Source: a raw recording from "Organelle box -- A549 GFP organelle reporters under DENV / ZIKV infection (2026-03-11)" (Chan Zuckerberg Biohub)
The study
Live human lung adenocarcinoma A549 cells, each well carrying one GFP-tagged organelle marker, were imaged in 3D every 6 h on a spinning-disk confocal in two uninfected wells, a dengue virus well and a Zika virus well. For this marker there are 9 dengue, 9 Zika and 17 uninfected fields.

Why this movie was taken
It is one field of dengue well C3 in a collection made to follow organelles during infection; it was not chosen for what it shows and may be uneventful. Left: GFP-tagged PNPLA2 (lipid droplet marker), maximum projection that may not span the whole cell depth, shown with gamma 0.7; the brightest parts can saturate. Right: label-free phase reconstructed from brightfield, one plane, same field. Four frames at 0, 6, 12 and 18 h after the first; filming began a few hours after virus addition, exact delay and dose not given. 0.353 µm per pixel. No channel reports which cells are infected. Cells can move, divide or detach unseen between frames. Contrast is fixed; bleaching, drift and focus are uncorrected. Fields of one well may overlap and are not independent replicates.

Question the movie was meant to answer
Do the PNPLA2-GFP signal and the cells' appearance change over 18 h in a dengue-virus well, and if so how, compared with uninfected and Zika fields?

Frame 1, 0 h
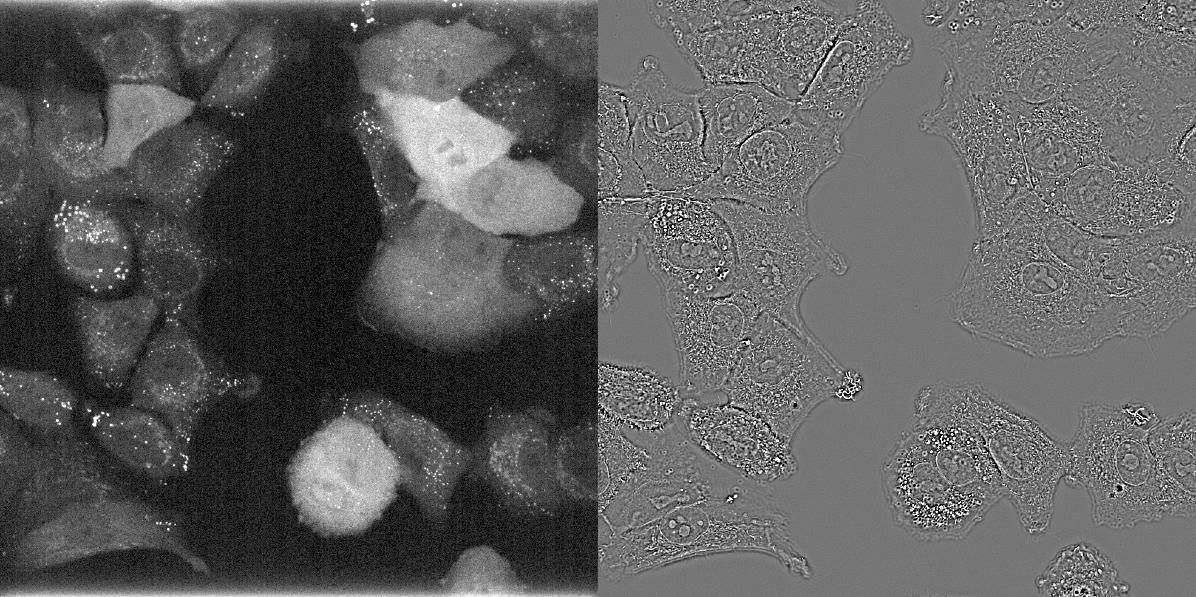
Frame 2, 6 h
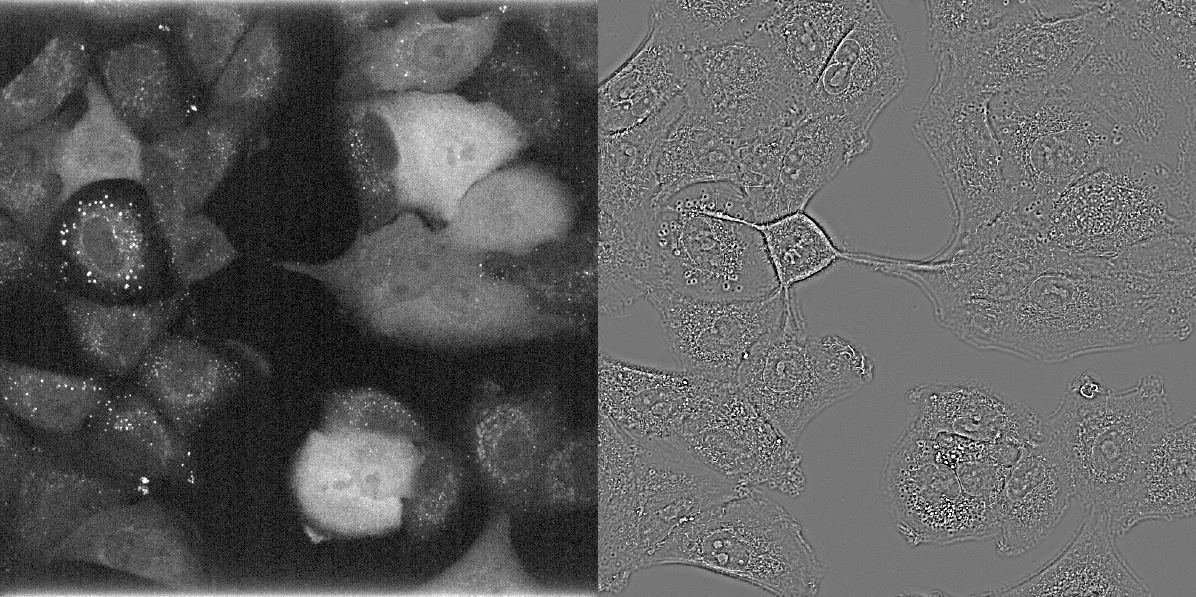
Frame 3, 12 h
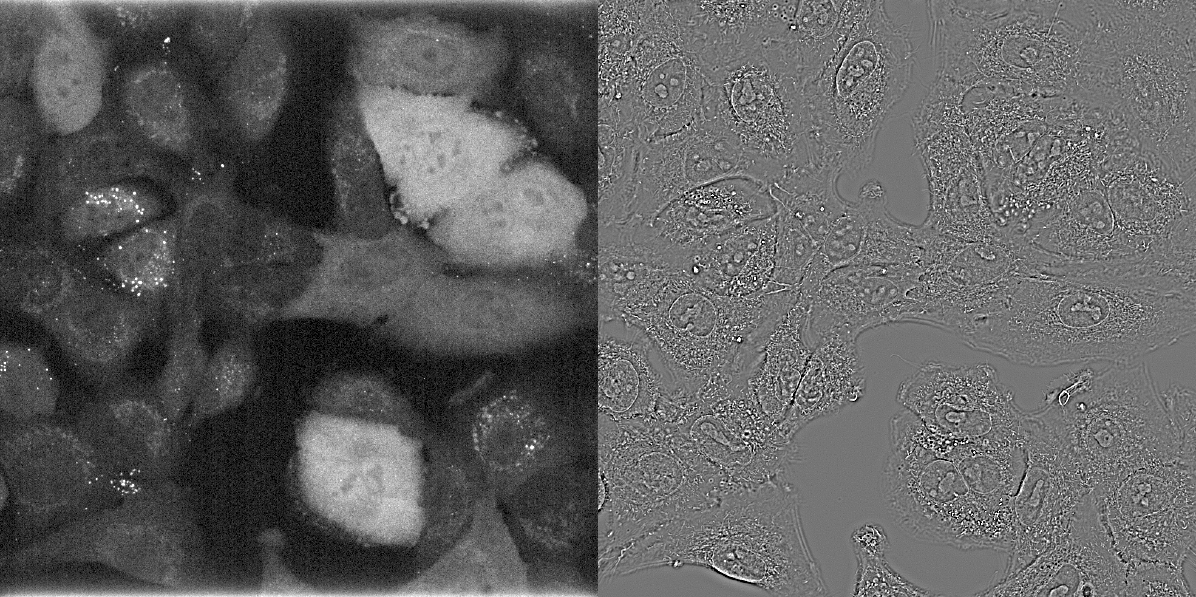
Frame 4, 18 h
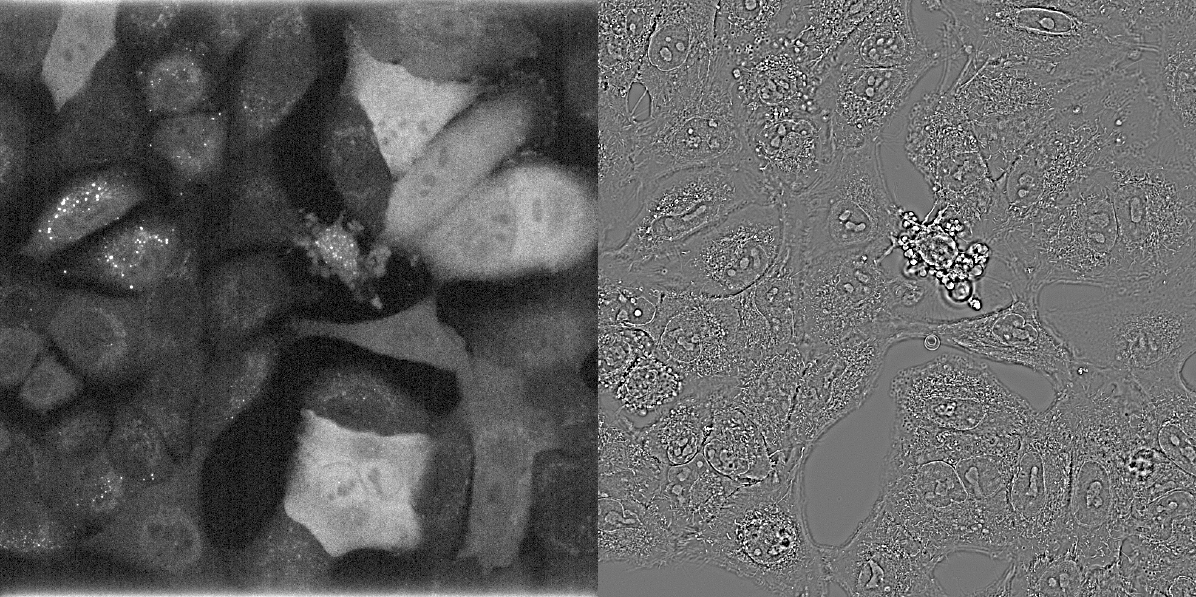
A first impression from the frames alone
Large PNPLA2 bodies persist and appear in both presumed daughters while small sites empty nearby. Large bodies are clustered at 0 h, ring the nucleus at 6 h, and occupy two adjacent smaller cells at 12 and 18 h, with about four fifths of the signal kept by the earlier measurement. Neighbours lose their fine puncta over the same interval. Large droplets have less surface per volume and may outlast small ones. The lineage could also be uninfected, or the bodies could be a different compartment, such as lysosomes or aggregates. Division was not caught, so inheritance is inferred.

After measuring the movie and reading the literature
One cell lineage kept its lipid-droplet marker spots
In a dengue-virus well where most bright lipid-droplet marker spots faded over 18 hours, one cell and the two cells that are probably its daughters kept almost all of theirs, while equally bright and equally broad spots elsewhere in the field disappeared.

No channel shows infection, no dye shows lipid and the division was not filmed; these tests cannot be run here. What can be measured is one lineage.

PNPLA2 is the lipase that begins the breakdown of stored fat and marks lipid droplets. In this dengue well one cell starts with about 30 very bright bodies. At 6 h they surround a single nucleus; at 12 and 18 h two cells with one nucleus each occupy the same footprint and both carry such bodies. Spot signal falls from 63.4k to 55.2k, 87% kept, and is split about equally (20 and 20 bright spots at 12 h) with the total conserved. By-eye nuclear areas of about 267, then 132 and 207 square micrometres fit a division. Inheritance is inferred, about 88%.

The rest of the field keeps 23%. The three other infected-well movies keep 22-27% and two uninfected ones 104% and 64%. The direction agrees with published droplet loss in dengue-infected cells, but with one well per virus the cause is not shown.

The first reader suggested that large bodies outlast small ones. Matched for brightness and breadth, focal spots go from 14 to 10 and outside spots from 13 to 0; spots touching saturation go from 27 to 27 and from 85 to 11. Small spots inside the lineage do not empty (19, 19, 32, 24), while those outside fall from 386 to 150. Results in favour of size: broad spots outside fall less than compact ones in 4 of 4 infected-well movies, and small spots in the lineage might be shrunken large ones. The two uninfected fields disagree with each other. Size may contribute but does not carry the result.

At 18 h no searched disc in the three other infected-well movies holds more than 6 very bright spots; the two focal cells hold 13 and 11. Uninfected fields still have discs of 10 to 17. The lineage therefore looks more like uninfected cells, which suggests but does not show that it was spared infection; a richer lipid supply fits as well.

The projection may miss part of the depth, and clipping hides partial dimming of the brightest bodies; neither easily spares one lineage in shared frames. The nearest paper opened on droplet loss is PMC5365115, and on division PMC6469922, where droplets polarise symmetrically before metaphase. What is left as new is one unstained lineage, chosen because it stood out. Fast imaging with a lipid dye, then antigen staining, would decide.

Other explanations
1) Size (less surface per volume). For: focal bodies start broader and brighter; outside the lineage broad spots fall less than compact ones in 4 of 4 infected-well movies (66 to 27 v. 267 to 54; 61 to 22 v. 318 to 84; 65 to 28 v. 233 to 69; 77 to 56 v. 337 to 38). Against: bright-and-broad spots vanish elsewhere (13 to 0 here; DENV_1 29 to 4, DENV_3 32 to 1, ZIKV_4 29 to 3); small sites persist inside; the uninfected fields disagree with each other (uninfected2_5 broad 63 to 59, compact 171 to 238; uninfected1_4 71 to 25, 340 to 276). Large-spot boxes elsewhere, spots >=100 at 0 and 18 h: 16 to 2, 6 to 0, 32 to 2, 17 to 8, 17 to 0, 27 to 4 (hand-drawn). Contributor 30%, main cause 12%.
2) Uninfected or late-infected lineage. For: the uninfected fields keep spot-rich places. Against: nothing direct. Untestable; about 40%, one form of the best explanation.
3) More lipid or slower breakdown in this lineage, whatever the infection. For: cell-to-cell variation. Untested; about 30%, the other form.
4) A second bright cell migrated in. Against: above. About 10%.
5) Lysosomes or aggregates. No dye; about 20%.
6) Measurement. Saturation could hide a partial fall in the brightest bodies, but saturated-spot counts in the lineage do not fall. About 5%.

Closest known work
Nearest, opened in passages: PMC5365115, fewer droplets in DENV-2-infected Huh-7.5.1 cells at 24 and 48 h. Same: direction of the surrounding loss. Differs: dye, population measure, no lineage. 
PMC3185800 (opened): review; dengue-induced autophagy lowers droplet volume. Same direction; no retaining cells in the passages read.
PMC11051834 (opened): review; DENV decreases in Huh-7.5, HeLa, HepG2, increases in other cells; A549 not in the passages read.
PMC6469922 (opened): droplets polarise symmetrically as NIH 3T3 cells approach metaphase. Fits equal sharing; no daughters followed in the passages read.
PMC11721518 (opened): GFP-ATGL on droplets; large droplets are thought to need lipolysis first. Source of the size idea; no infection.
PMC2663816 (opened): droplet variation within a clonal line, in adipogenesis.
PMC10199480, PMC2760139: search hits, not opened.
Left as new: one unstained lineage that keeps its spots while the field empties.

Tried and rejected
Plain bleaching as the sole cause: rejected, the lineage and its neighbours share every frame and uninfected fields keep more. Noise in small spots: inverted-image control; the 20-30 class is noise-dominated in the lineage at 0 h (16 v. 14) and was dropped. Box-edge effects: small. Saturation: matched counts do not fall in the lineage. Hand-drawn boxes for other cells take in neighbours later, so discs found by an unattended search were added; discs are not cells and may hold debris (e.g. DENV_1 near 195,135 at 0 h). Thinning of bodies from 0.82 to 0.61 um: not interpreted, near pixel limit and focus uncorrected. PROJECTION: it may omit part of the cell depth, so bodies leaving the projected slab could count as lost, and bodies from overlapping cells merge; this cannot be tested without the stack. It would have to spare one lineage in the same frames. Gamma was undone; clipping remains. The lineage was picked by the first reader because it stood out, so it is not a frequency estimate. No direct paper on droplet inheritance by daughters found in title/abstract searches.

